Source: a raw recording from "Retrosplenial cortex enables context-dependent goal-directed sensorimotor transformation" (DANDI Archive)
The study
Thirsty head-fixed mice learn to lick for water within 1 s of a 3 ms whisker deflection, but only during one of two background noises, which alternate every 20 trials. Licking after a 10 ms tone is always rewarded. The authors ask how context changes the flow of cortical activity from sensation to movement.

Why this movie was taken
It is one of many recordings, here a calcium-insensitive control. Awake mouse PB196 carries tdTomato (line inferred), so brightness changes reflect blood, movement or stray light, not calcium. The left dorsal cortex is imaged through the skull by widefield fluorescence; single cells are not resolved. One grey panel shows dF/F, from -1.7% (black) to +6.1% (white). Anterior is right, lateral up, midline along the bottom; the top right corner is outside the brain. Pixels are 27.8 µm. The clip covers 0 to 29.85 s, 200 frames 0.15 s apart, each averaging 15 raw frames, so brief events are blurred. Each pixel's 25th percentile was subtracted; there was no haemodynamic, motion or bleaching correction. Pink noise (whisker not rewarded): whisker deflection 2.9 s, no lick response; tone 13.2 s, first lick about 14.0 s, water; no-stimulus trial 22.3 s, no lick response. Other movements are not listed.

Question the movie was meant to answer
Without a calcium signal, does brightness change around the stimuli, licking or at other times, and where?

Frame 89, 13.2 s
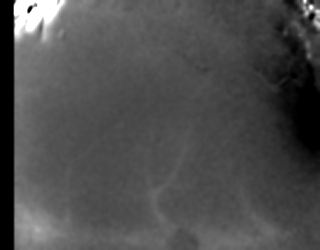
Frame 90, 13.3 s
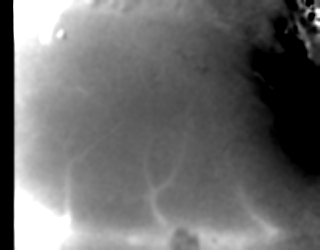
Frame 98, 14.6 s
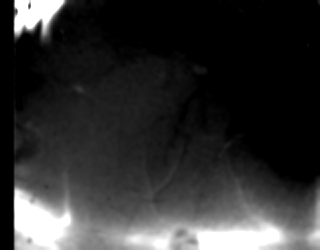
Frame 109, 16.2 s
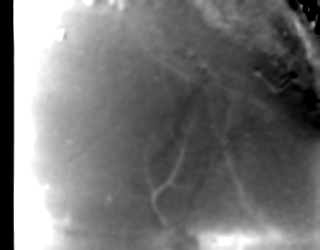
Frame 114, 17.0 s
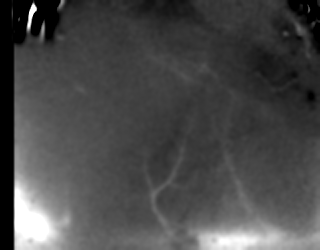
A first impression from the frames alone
Slow dark branch after the tone and first lick, a candidate dilating pial artery. Seen: a branching dark line absent at 13.5 s is visible by 14.4 s, is strong at 15.3 s, survives the abrupt field change at 16.2 s beside a strongly bright fork, and is only a smudge at 17.0 s. Established: dilating pial arteries absorb more light and rise and recover over seconds. Inference: its smooth course through abrupt margin jumps separates it from displacement and makes it the best candidate for true vasodilation here. Its relation to tone, licking or arousal is unknown from one trial.

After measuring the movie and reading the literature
One brain surface vessel briefly darkens after licking
In one control mouse whose brain glow does not report nerve activity, the same branching surface vessel darkened for a few seconds after each of four rewarded lick trials in two sessions, most likely because an artery widened, although its identity, its width and what triggered it were not tested.

What is missing comes first: no artery/vein map, vessel diameter, raw image or movement record was available, and the one testable timing claim, lick-locking in a second session, did not reach significance (p = 0.096). What follows is a well-seen darkening with an inferred cause.

When a mouse engages with a task its surface arteries often widen, and wider arteries absorb more light. PB196 carries a calcium-insensitive red protein, so vessels can show without nerve activity on top. After the tone at 13.2 s and first lick near 14.0 s, a branching line beside the midline fork darkens. It departs from baseline at 14.1 s, is deepest (-0.36%) at 15.6 s and has half recovered at 17.25 s. None of 300 random paths and none of 110 other windows in the clip falls as far. Whisker and no-stimulus trials, both without lick response, give nothing.

Displacement gives paired edges. The fork shows them briefly; the branch is one symmetric trough that stays in place and ignores the fork's edge signal and regional brightness. Focus is harder: small-scale texture correlates with the branch (r = -0.51), although neighbouring vessels change with opposite sign.

In a second session of PB196, the path moved only by vein registration darkened after 3 of 3 rewarded licks, each deeper than 300 of 300 random paths, and lost the effect 8 pixels away. So place repeats. The third dip deepens late, near a field change. In PB198 one of two licks is followed by a significant late darkening, both by early brightening; PB195's vessel darkens after a whisker stimulus without lick response and follows the field at r = -0.87. The claim is therefore 4 of 4 trials in one mouse, not a rule.

Could processing make it? Each frame averages 15 raw frames, so fast lick-rate shaking becomes blur; blur would lighten the centre of a vessel that is dark in the raw image, the opposite of the branch, though it could contribute to the fork's brightening. I could not check the raw image. The percentile baseline only sets zero per pixel, and clipping spoils frames 100-101 only. One clip was excerpted per session, so trials were not sampled widely.

Arterial dilation is my reading at about 70%. The trigger is open. The source paper uses these mice to show that early sensory responses are absent, and I found no mention of vessels. The nearest paper, PMC11931294, already shows arteries gaining and large veins first losing haemoglobin around locomotion. What remains is a single-mouse example, useful as a caution.

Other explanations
1. In-plane displacement (about 0.07): predicts paired edges; the branch shows a symmetric trough, r = -0.07 with the fork's edge signal. Real displacement affects the fork.
2. Axial movement or focus (about 0.12): one-signed change is possible. Against: neighbouring vessels change with opposite signs. For: texture r = -0.51. Vessels at different depths could respond differently, so not excluded.
3. Vein filling or oxygenation change (about 0.1): vessels reaching the midline brighten while this one darkens, but no angiogram.
4. Processing (about 0.01), see full report.
Trigger (tone, arousal, licking, body movement, water): undecided. PB195's vessel darkens -0.14% after a whisker stimulus with no lick response, and brightens by +0.3 to +0.5% after a tone without lick; it tracks the field at r = -0.87, so movement or field effects can drive such a line.

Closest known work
Nearest: PMC11931294 (opened): in awake mice locomotion raises total haemoglobin in the whisker-region artery while large draining veins first lose it. Same: opposite signs in artery and large vein around behaviour. Differs: reflectance imaging, locomotion, thinned window, 2343 events; here four licked trials of one mouse, single-wavelength fluorescence through skull. Left as new: only that such a vessel-shaped change can be seen in single rewarded trials in this tdTomato control.
PMC8285666 (opened passages): tdTomato controls in a whisker/lick task had small intrinsic signals, positive in midline and frontal regions, negative in visual cortex about 1 s after a visual stimulus. Same marker and kind of task; regions, not an artery.
PMC12119086 (opened passages): GFP brightness varies inversely with vessel cross-section, and licking and chewing move the brain. Same mechanism and caveat; visuomotor task.
PMC7556878 (abstract only): locomotion drives robust arterial dilation.
PMC8802326 (abstract only): facial and body motions drive haemodynamic signals.

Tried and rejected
Paired-edge displacement: negative for the branch, positive on the fork. Field brightness: r about 0 in the event. Location nulls: passed in both PB196 sessions. Time null: passed in the main clip, not in the second session. PB198, location null: after the 12.3 s lick bright first (+0.28%), then dark at 2.1-3.6 s (-0.14%, 0 of 150 paths as deep); after the 26.8 s lick bright (+0.16%), then -0.05 and -0.04% (6 and 11% of paths as deep), not significant. PB195: no lick response, yet -0.14% after the whisker stimulus, and r = -0.87 with the field. Other session after about 25.5 s discarded (large image shift). Four literature searches found nothing on this event.

